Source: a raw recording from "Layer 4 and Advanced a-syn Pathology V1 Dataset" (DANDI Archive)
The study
Alpha-synuclein preformed fibrils, which seed Lewy-like aggregates, were injected into mouse primary visual cortex (V1), and neuronal calcium was imaged there in vivo: layer 4 at 3-6 months, and Thy1-jRGECO1a mice at an advanced stage (11-13 months).

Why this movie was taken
It is one of many recordings collected to follow V1 activity, and was not chosen for what it shows. Live Thy1-jRGECO1a mouse 1165, 13 months after injection; the file does not say whether it received fibrils or was a control. Two-photon imaging of jRGECO1a, a red calcium indicator in excitatory neurons, brighter when they fire; it does not label aggregates. Left: fluorescence, fixed contrast. Right: dF/F of the same field against each pixel's 30th percentile, 0% black to +37% white; fine speckle is noise, embossed edges are tissue motion. The run is labelled DG, read as drifting gratings; stimulus times are not stored. Clip 0 to 59.6 s, 150 frames, 0.4 s apart, each averaging 4 raw frames (265-864 of 1500, 10 Hz). Frames were rigidly aligned (largest shift 13 px) and smoothed in time and space, so brief or small events are blurred. Scale not recorded; the view may be rotated or mirrored.

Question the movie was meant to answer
Does calcium signal in V1 neurons change during a visual stimulation run, and if so where and when?

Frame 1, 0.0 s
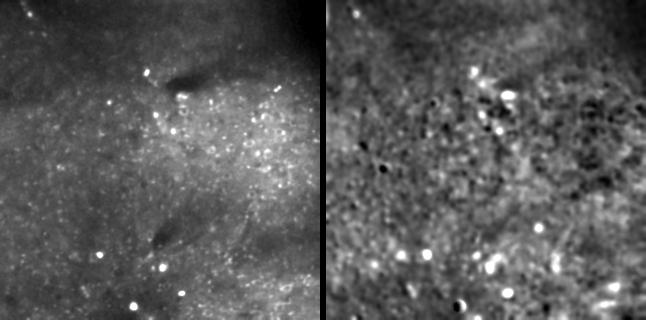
Excitatory neurons of mouse V1 fill this field, expressing jRGECO1a from the Thy1 promoter. When such a neuron fires, calcium enters through voltage-gated channels and binds the indicator, which brightens within tens of milliseconds and decays over hundreds (half-decay 110-180 ms in Thy1 lines, PMC6181368), so dF/F reports recent spiking indirectly. In healthy V1, a drifting grating drives mainly neurons tuned to its orientation and direction, so responses are usually sparse. The run asks whether that activity persists at this advanced stage, though this mouse's treatment is unknown.

Many somata on the right appear as rings, as expected when the indicator fills cytoplasm but is excluded from the nucleus. The dark oval gaps are probably blood vessels, which carry no indicator. The few very bright compact spots could be indicator-filled cells, or lysosomal indicator (known for jRGECO1a, PMC4846379) or lipofuscin in an old brain; they are not evidence of aggregates.

The whole field starts well above baseline, typically by about 18%, and the dense right-hand population somewhat less, about 12%, pitted with darker soma-sized spots. Against that, several compact spots in the lower field and a small group beside the upper vessel stand out, and one lower spot continues into a faint thin streak, possibly a dendrite. A lower spot with paired bright and dark edges reflects motion. Without stimulus times, these elevations could be evoked or spontaneous.

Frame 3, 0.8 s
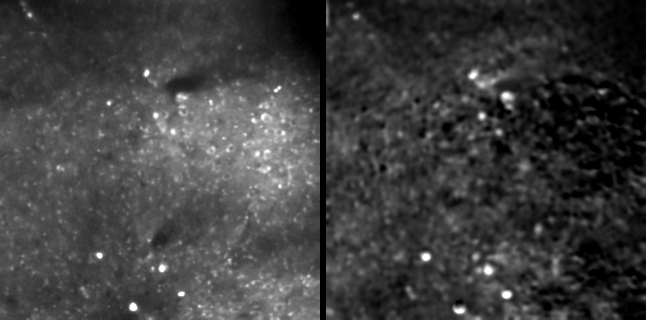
Calcium appears to be falling in a subset of lower-field neurons, while a broader drop has a less certain cause. The spot with the attached streak, the pair near the lower right edge and two spots in the lower left lose about half or more of their contrast by 0.8 s; the neuron nearer the centre, right of the lower vessel, falls more slowly and is still visible then. That fits calcium clearance and indicator unbinding after bursts that began before the clip, at different moments in different cells. The streak fades with its spot, as expected if it is that cell's dendrite.

The wider dF/F drop runs through both steps, spans the field and goes lowest in the dense right-hand population. Falling neuropil activity could contribute, but the streaky texture there suggests slight tissue motion or a focal shift, so this is not clear evidence of silencing.

The strongest spots still elevated in the lower field coincide with very bright compact objects, so I would now be more cautious about calling them active neurons.

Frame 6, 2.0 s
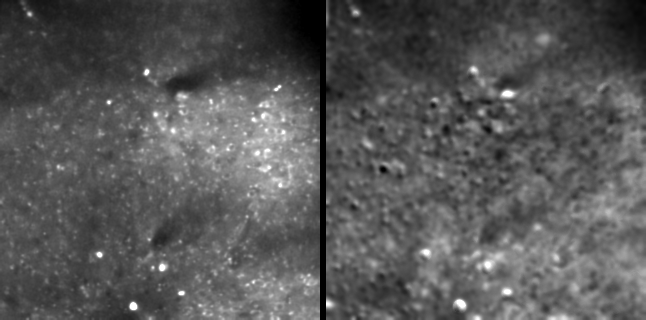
Neuropil calcium probably rises across much of this V1 field, with little sign of a matching response in individual cell bodies. The signal stays low through 1.2 s, begins to recover by 1.6 s and climbs further by 2.0 s, most strongly toward the right and lower right. The rise is smooth and diffuse, as expected when many dendrites and axons are active together, whether from visual input or a change in arousal.

Motion remains a rival explanation: the streaks on the right disappear as paired bright and dark edges sharpen left of centre and below the upper vessel, so the tissue position or focal plane changed too. This quick recovery argues against lasting silencing of the right-hand population.

Two localized rises are better candidates for cell activity: a soft spot above the upper vessel, newly clear at 2.0 s, and a small lower-right spot that had faded after 0.8 s and returns. The bright compact objects stay elevated, adding no clear evidence of firing.

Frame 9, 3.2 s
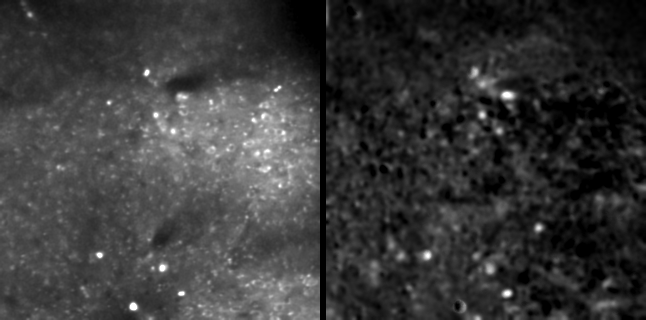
One neuron, probably the cell at the lower right of the lower vessel flagged at 2.0 s, probably fires again. Its dF/F jumps by 2.4 s, peaks at 2.8 s about as high as at the start of the clip, and remains visible at 3.2 s while its surroundings go dark. It stays round, without paired edges, and matches no very bright compact object, which favours a burst of spikes. However, right-hand somata smear sideways at 2.4-2.8 s, so the tissue is moving during the rise, and a focal shift or movement-linked arousal could both be involved. A small group in the lower left rises at 2.4 s and weakens by 3.2 s; the soft spot above the upper vessel peaks at 2.4 s and is gone by 3.2 s.

The diffuse signal crests at 2.4 s, then falls steeply, most in the dense right-hand population. Neuropil activity that ended after a brief volley would fit, since jRGECO1a can decay this fast, but the same movement could add to it. The lowest compact object turning from bright to dark-edged confirms motion, and its earlier elevation was probably not firing.

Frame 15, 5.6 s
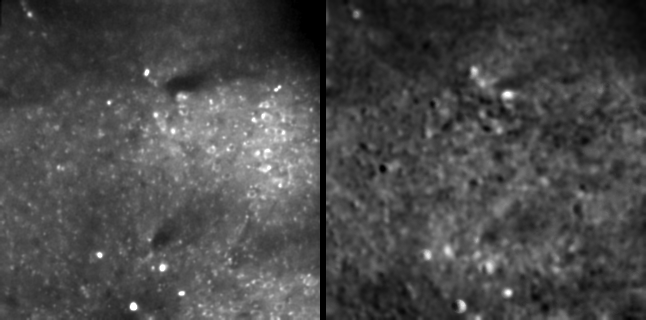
The neuron beside the lower vessel has stopped firing. Its dF/F drops sharply by 3.6 s and is gone by 4.0 s, a decay over hundreds of milliseconds that suits jRGECO1a and strengthens the reading of a brief burst.

The diffuse signal bottoms out at 3.6-4.0 s, deepest in the right-hand population. It recovers from the left and centre first, then steps up on the right between 5.2 and 5.6 s. Returning neuropil activity may contribute, but the streaks on the right vanish in that same step while dark edges reappear left of centre, as at 2.0 s, so a tissue or focal shift probably explains much of it. A few right-hand spots brighten around 4.8 s among dark edges and blend away by 5.6 s, making them weak evidence of firing.

A better candidate is a lower-left spot beside a compact object but distinct from it. It builds from about 4.4 s and is clear at 5.6 s, probably a neuron becoming active.

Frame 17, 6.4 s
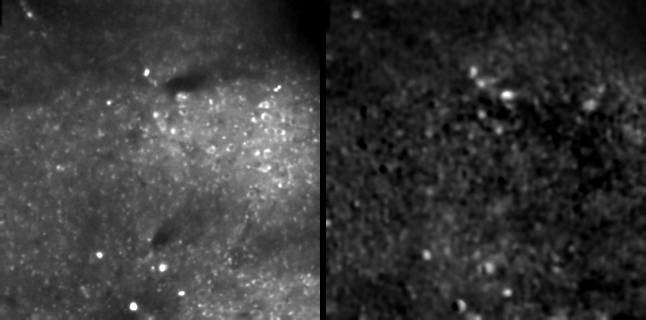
A neuron in the upper part of the dense right-hand population is probably starting to fire. Its dF/F is faint at 6.0 s and clear at 6.4 s, and it coincides with a ring-shaped soma, the pattern of a neuron with cytoplasmic indicator. It brightens while its surroundings darken, which a field-wide focal shift alone would not easily explain, though a local shift could still contribute. The smaller rise just above it lies by a bright compact pair and is less trustworthy.

The lower-left candidate neuron dims by 6.0 s and is gone by 6.4 s, consistent with calcium clearing after a short burst, though the wider fall probably contributes.

The diffuse signal dips slightly by 6.0 s, then drops sharply across the field by 6.4 s, deepest on the right. This is the third such fall, after those near 0.8 and 3.2 s. Recurring neuropil volleys or repeated tissue movement could produce it; without stimulus times, it cannot be tied to gratings.

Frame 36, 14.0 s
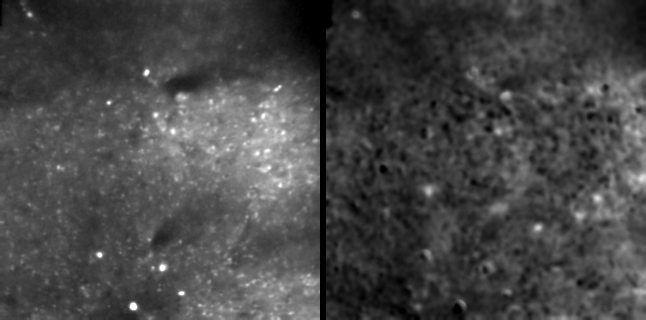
A neuron at the lower edge of the dense right-hand population fires strongly, the clearest response so far. It is absent at 7.6 s, saturates dF/F from 8.8 to 9.6 s as its ring-shaped soma brightens, is faint at 10.4 s, then rises to a smaller level from 11.6 to 13.2 s. Two bursts would fit, since its neighbours stay quiet, somata stay sharp and a focal shift should move them together. Whether gratings drove it is unknown. The neuron right of the lower vessel also rises weakly around 10.0 s with the tissue still.

At 7.6 s the diffuse signal rises on the left and centre, with a few small spots near the lower vessel and two in the upper right-hand population, while somata stay sharp. This makes local neuropil activity likelier here than in earlier rises. It fades by 8.4 s, rises weakly again at 9.2 s and is lower by 10.4 s.

By 14.0 s the right-hand somata smear and dark spots spread, so many of the new bright spots there probably reflect tissue movement, although two round ones, right of the lower vessel and at the population's lower edge, could be firing cells. The group beside the upper vessel, which had declined only slowly until then, dims with that shift; I earlier counted it as activity, but its elevation probably reflects focal position.

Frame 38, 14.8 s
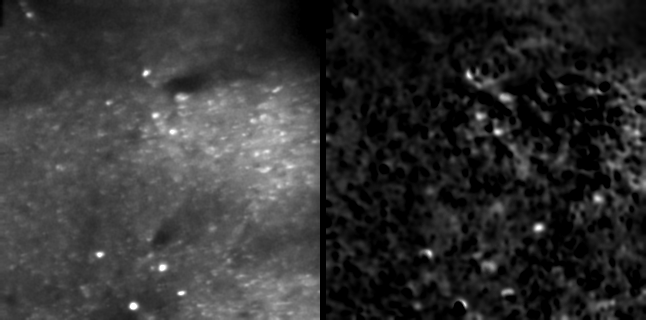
The V1 tissue probably moves strongly here, so the steep dF/F collapse is poor evidence that neurons have fallen silent. From 14.4 s, dark voids multiply across the dense right-hand population, and by 14.8 s they are spread through most of the field while small somata lose contrast and smear sideways. Displaced or defocused somata would leave such voids at their usual positions; falling neuropil calcium could add to the drop. A bout of running or grooming might cause the movement, but behaviour is not shown.

Two cells may be firing through this: one right of the lower vessel, and one at the lower edge of the right-hand population. Both brighten by 14.4 s and stay round and compact at 14.8 s, the first still rising and the second slightly dimmer. Their different courses favour separate activity, though a focal shift bringing these cells into view remains possible.

The spots brightening below the upper vessel match very bright compact objects, so they probably reflect position.

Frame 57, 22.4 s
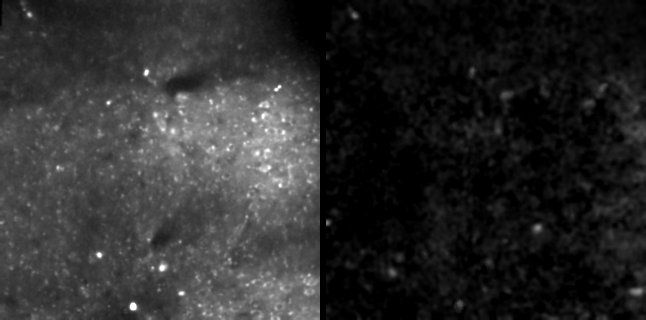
V1 tissue settles back into place, and several neurons and the neuropil then rise together briefly. By 16.0 s the somata are nearly sharp again and most dark voids have filled, so the collapse at 14.8 s was largely movement rather than silencing. The right-hand population is lowest at 16.4-16.8 s, rises briefly at 17.6-18.0 s and drops again by 18.8 s.

A ring-shaped soma at the lower edge of the right-hand population, next to the cell noted at 14.8 s, fires at 17.6-18.4 s, peaking at 18.0 s as its whole ring brightens.

At 20.0 s, diffuse dF/F rises across the centre and right while three compact, soma-sized spots brighten in the upper right-hand population; the cell that fired at 8.8 s joins weakly by 20.4 s. The three are gone by 21.2 s. With somata still sharp, a shared volley of firing is likelier than a focal shift. A grating or a change in arousal could drive it.

The neuron right of the lower vessel fades by 17.2 s, returns weakly near 18.0 s, disappears and returns at 21.6-22.4 s with somata sharp. This strengthens the case for repeated bursts.

By 22.4 s the diffuse signal is low again, most clearly on the left, probably from reduced neuropil activity.

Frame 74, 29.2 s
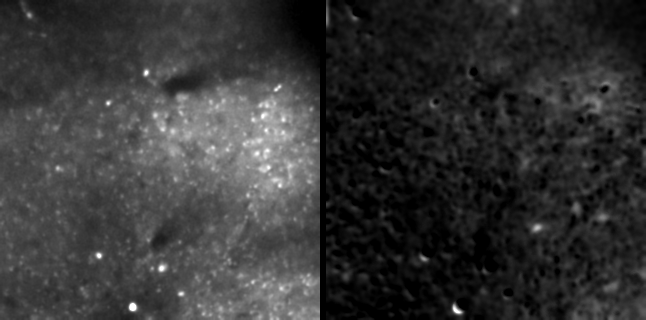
A neuron at the lower edge of the dense right-hand population fires strongly, the same ring-shaped soma that fired at 8.8 s. It is silent at 23.6 s, rises from 24.0 s, saturates dF/F at 24.8-25.2 s, is weaker at 25.6 s and gone by about 26.0 s. A cell between the two vessels peaks at 24.4 s and fades by 25.6 s, while a spot beside the lower vessel peaks at 25.2 s. Somata are still sharp, so independent bursts are likely. The weak diffuse rise on the left and centre at 23.6 s, as the right stays low, suggests local neuropil activity.

From 26.4-26.8 s the tissue shifts and stays displaced: right-hand somata blur, dark spots appear at their usual positions, and compact objects gain crescent edges. The diffuse brightening in the upper right could be defocused soma light.

The neuron right of the lower vessel disappears after 22.4 s, then begins to rise at about 26.0 s, just before the blur, and stays bright to 29.2 s. That onset favours firing, possibly by a cell linked to arousal or movement, but holding through the displacement means focus may contribute.

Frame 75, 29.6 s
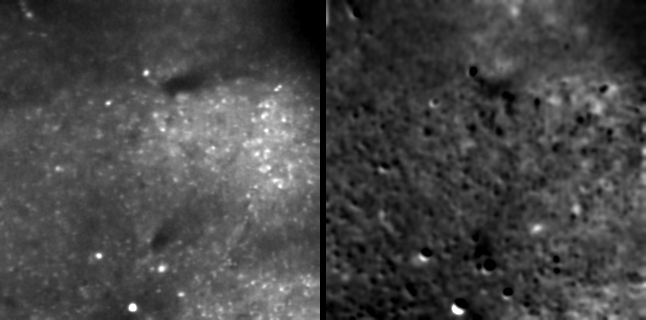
Neuropil calcium probably rises across much of this V1 field while the tissue is still displaced. Within 0.4 s, diffuse dF/F climbs almost everywhere, including above the upper vessel, where few somata are resolved. The lower vessel and the edge of the upper one stay dark, which argues against a uniform change in brightness. However, dark spots and the crescents on compact objects also become more pronounced, so a further focal shift could explain part of the rise. A bout of running or arousal could cause both movement and activity, but behaviour is not shown.

The neuron right of the lower vessel stays bright, rising only about as much as its surroundings, so there is no clear new burst. A compact spot to its upper right brightens more than its background, while the next spot to the right fades into it. These opposite changes hint at separate cell activity, but local displacement could also produce them. The new partial rings nearby may be displaced soma edges, so I would not count them as firing.

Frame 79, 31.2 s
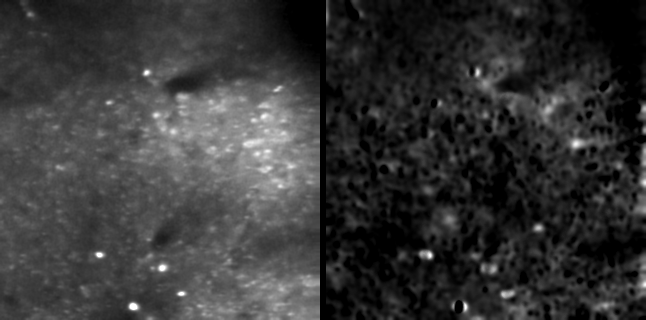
A neuron at the lower edge of the dense right-hand population probably fires a burst while neuropil activity crests around it. Its dF/F saturates at 30.0 s, before the worst smearing, stays high at 30.4 s, weakens by 30.8 s and is nearly gone by 31.2 s. It grows from one of the partial rings I dismissed at 29.6 s, so that ring may have been its early rise. A compact spot up and to the left of the lower vessel follows a similar course, peaking at 30.4 s, and is probably a second active cell.

The diffuse signal peaks near 30.0 s, then collapses by 31.2 s. Somata stretch sideways from 30.4 s and dark voids multiply, so tissue movement probably explains much of this fall. The two spots that brighten in turn in the upper right-hand population, at 30.4 s and 30.8-31.2 s, are also smeared and could be displaced somata.

The neuron right of the lower vessel stays elevated but dims slightly by 31.2 s.

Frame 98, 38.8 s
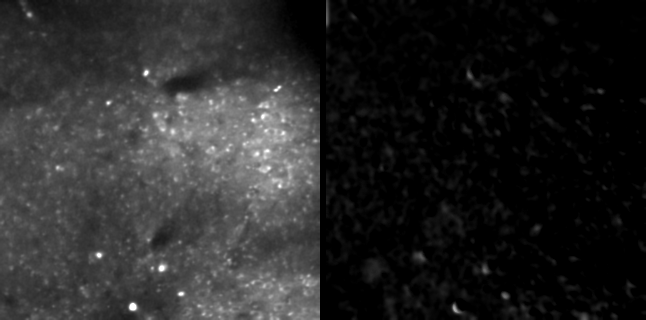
A small set of neurons in the dense right-hand population fires in a staggered sequence while the tissue is comparatively still. By 32.4 s the somata are sharp again and the dark voids are gone, confirming that displacement drove much of the collapse at 31.2 s. A spot at the left of the population peaks at 34.8 s, an upper cell at 35.2-35.6 s, and several others, the strongest on a ring-shaped soma at the lower edge, at 36.0-36.4 s. That soma is the cell that fired at 8.8 and 24.8 s. All are gone by 37.6 s. Different timing with little motion makes brief, separate bursts likely, evoked or spontaneous.

The neuron right of the lower vessel was gone by 32.4 s but returns at 33.6-34.8 s with somata sharp, so firing is likely there. It rises again at 37.6-38.4 s and is faint at 38.8 s.

That second return falls in a new movement: right-hand somata smear at 38.0-38.8 s while diffuse dF/F rises across the field to 38.4 s and then drops. Movement probably contributes to both, though neuropil activity could too. Earlier passing rises, at 34.0 s and 36.0 s, came with the tissue still and are better candidates for neuropil.

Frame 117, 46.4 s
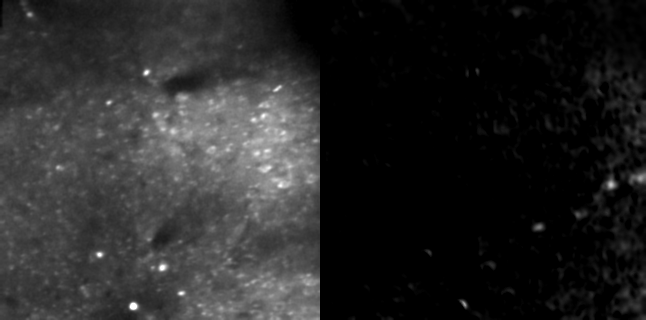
A neuron at the lower edge of the dense right-hand population fires strongly, the same ring-shaped cell seen at 8.8, 24.8 and 36.4 s. It is silent at 42.4 s, saturates dF/F at 44.0-44.4 s, dips by 45.2 s, rises a little again at 45.6 s and is gone by 46.4 s. Its ring brightens in place while its neighbours stay dark and sharp, so one long or two close spike bursts are much likelier than motion. Lasting over two seconds suggests many spikes. A cell revisited by its preferred grating could repeat like this, but so could spontaneous bursting.

Neuropil calcium probably rises weakly across the field at 41.2-41.6 s; the oblique streaks at 40.0 and 42.4 s look more like tissue motion.

By 46.4 s the tissue moves again: right-hand somata smear sideways and dF/F collapses on the left and centre while the far right brightens. The new far-right spots are therefore weak evidence of firing. The neuron right of the lower vessel also returns with this shift. Its returns at about 18, 22, 26, 34, 38 and 46 s are spaced near multiples of 4 s, which hints at a repeating drive, but this one and some others coincide with movement, so focus may contribute.

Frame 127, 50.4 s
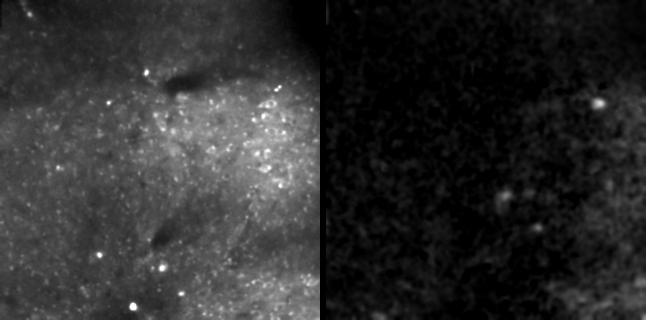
A neuron in the upper part of the dense right-hand population probably fires as the tissue settles. Its dF/F is faint at 49.6 s and strong by 50.0-50.4 s, coinciding with a ring-shaped soma beside, but not the same as, the one seen at 6.4 s. A second spot, between the vessels, also becomes clear by 50.4 s after a weak hint at 48.4 s. Their different onsets fit separate bursts.

Before this, the field goes almost black and is darkest at 47.2 s, about 5% below baseline, when somata are still recovering from the smear. It remains nearly as dark at 47.6 s with somata mostly sharp, so smearing alone cannot explain the low signal. Quiet neuropil or a persistent focal shift could. The patchy rise at 48.4 s does not last; a smoother rise by 50.0-50.4 s, strongest on the right, fits returning neuropil activity, though refocusing may add to it.

The neuron right of the lower vessel disappears, then returns at 50.4 s, about 4 s after its last rise and with somata mostly sharp, so firing is again likely.

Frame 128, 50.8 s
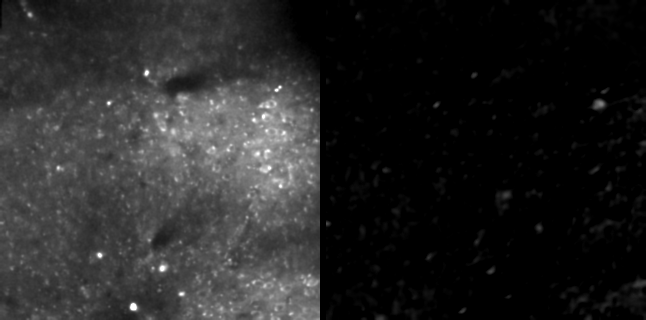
Neuropil calcium may be falling abruptly across this V1 field, but a small tissue shift accompanies the drop. The diffuse dF/F that had returned on the right by 50.4 s is almost gone within 0.4 s, leaving only patches at the right edge. Bright crescents appear on the same side of several compact objects, and oblique streaks on the right, so the tissue has moved sideways slightly. A small lateral shift alone should barely darken smooth neuropil, so a focal change, reduced activity or both probably contribute. The speed of the drop makes the smoother rise at 50.4 s weaker evidence of neuropil activity than I suggested.

The upper right-hand neuron, the cell between the vessels and the one right of the lower vessel all dim but stay above their surroundings. Calcium clearing after separate bursts would fit, but because they dim together with the background, this does not show that firing has stopped. No new cell clearly fires.

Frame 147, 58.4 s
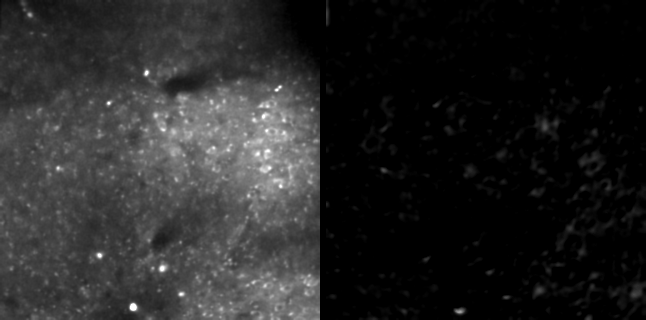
A few neurons probably fire briefly and at different times while most of this V1 field stays quiet. The three cells still elevated at 50.8 s are gone by 52.0 s, as expected once calcium clears. By then a new compact spot is bright between the dense right-hand population and the lower-right cells. It is gone at 53.2 s and returns weakly in the same place at 55.6-56.0 s. It is slightly elongated beside a thin oblique structure, so it could be a soma or part of a dendrite. A different spot, between the upper vessel and the population's lower edge, appears at 53.2 s and is gone by 54.4 s; somata are sharp then, so firing is plausible.

Neuropil on the right and lower right rises at 53.6-54.0 s with the tissue still and is fading by 54.4 s, a better candidate for shared activity than most.

The tissue then moves again: somata smear at 55.2-56.0 s, which weakens the evidence from the returning spot. The patchy signal from 57.2 s spreads by 58.4 s into networks and partial rings around dark gaps, while the lowest compact object brightens at its edge. Displacement or refocusing probably explains much of that, so I would not count those rings as firing neurons.

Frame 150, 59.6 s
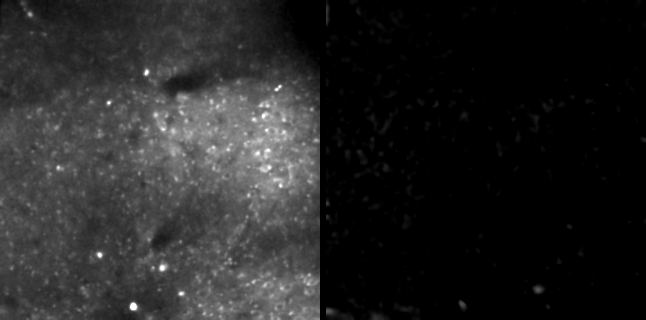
One neuron to the lower right of the lower vessel probably stays active as the clip ends, while the rest of the field falls to a low signal. Its compact dF/F spot is already faint at 58.4 s, then strengthens slightly and holds through 59.6 s as its surroundings darken. It matches no very bright compact object, so sustained or repeated spiking is plausible, although a focal contribution remains possible. A smaller spot above and to its right persists to 59.2 s but is fading by 59.6 s, making it a weaker candidate.

The right-hand networks and partial rings lose most of their signal by 58.8 s and are nearly gone by 59.6 s. Somata smear at 58.8-59.2 s and are sharp again at 59.6 s, and the edge on the lowest compact object changes sides, so movement probably explains much of this collective loss, though falling neuropil calcium may add to it. The faint flecks appearing on the left probably reflect the same shift.

Over the whole clip, sparse neurons burst intermittently, and several of them, like the movement itself, tend to recur at about 4 s intervals. That hints at a repeating stimulus but does not prove it, and nothing here bears on pathology.

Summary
Excitatory V1 neurons admit calcium when they spike, and jRGECO1a reports this as brief brightening of somata and, more diffusely, of neuropil. Here sparse neurons fire in short bursts. The clearest is one ring-shaped cell at the lower edge of the dense right-hand population. It bursts near 9.2 s, more weakly at 11.6-13.2 s, then near 25, 36 and 44-45.6 s, always with the tissue sharp. A neighbour fires at 18.0 s and probably at 30.0-30.4 s. Two different upper right-hand cells probably fire at 6.4 and 50.4 s, and others in a staggered sequence at 34.8-36.4 s. A shared volley probably occurs at 20.0 s. A neuron right of the lower vessel brightens about a dozen times, often during movement but also at 10, 22 and 34 s when the tissue is still.

Neuropil probably rises and falls several times, but tissue movement at 2.4-2.8, 14.0-15.6, 26.4-31.6, 38.0-38.8, 46.0-47.2, 55.2-56.0 and 58.8-59.2 s confounds much of the field-wide change. Baseline also sinks slowly: typical dF/F falls from about 18% at 0.0 s to about 2% below zero by 59.6 s. Bleaching, focal drift or declining activity could explain that.

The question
Partly. Calcium does change during the run, most convincingly in individual somata that brighten while neighbours stay quiet and sharp: at the lower edge of the right-hand population (9.2, 18.0, 25, 36 and 44 s) and in an upper right-hand cell (50.4 s). Diffuse rises at 7.6, 20.0 and 53.6-54.0 s come with sharp somata and probably include neuropil activity; those at 2.4, 14, 30, 38 and 46 s are confounded by movement.

Small local signals also tend to recur about every 4 s. The same 4 s rhythm is strong in the diffuse signal of another grating run from this mouse, weaker in grating runs from two other mice, and absent from two spontaneous runs, one of them this mouse in the same area. The likeliest cause is the stimulus cycle. The weak point is that tissue movement here follows the same rhythm, and once blurred frames are removed the rhythm is only suggestive. Elsewhere, much sensory-evoked V1 activity has been traced to small body movements (PMC9905016, for sounds). So stimulus pacing is probable, but no single response can be called visually evoked or tuned. With treatment unknown and no aggregate label, nothing bears on pathology.

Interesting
1. One ring-shaped soma fires repeatedly, its main peaks 16, 11 and 8 s apart, roughly whole numbers of 4 s cycles. I am confident of the bursts and that it is the same cell, because its position repeats to within about half a pixel. A preferred grating recurring would fit, as would chance in so few events. Traces aligned to stimulus logs would test it.

2. The neuron right of the lower vessel returns at intervals near 4 s, usually with movement. It rises at about 26.0 s, just before the tissue blurs, which favours an arousal-linked or visually driven cell over a pure focal effect; confidence is moderate. Running and pupil recordings, with a calcium-independent reference fluorophore, would separate these.

3. Very bright compact objects persist without clear transients, and several are also present in the same mouse's spontaneous run; their initial dF/F elevation turns into motion-related crescents. They could be lipofuscin, lysosomal indicator (jRGECO1a forms lysosomal puncta, PMC4846379) or unhealthy filled cells. I am moderately sure that they are not normally firing neurons. Spectral imaging, indicator-negative aged mice and matched histology for lysosomal and phosphorylated alpha-synuclein markers would distinguish these.

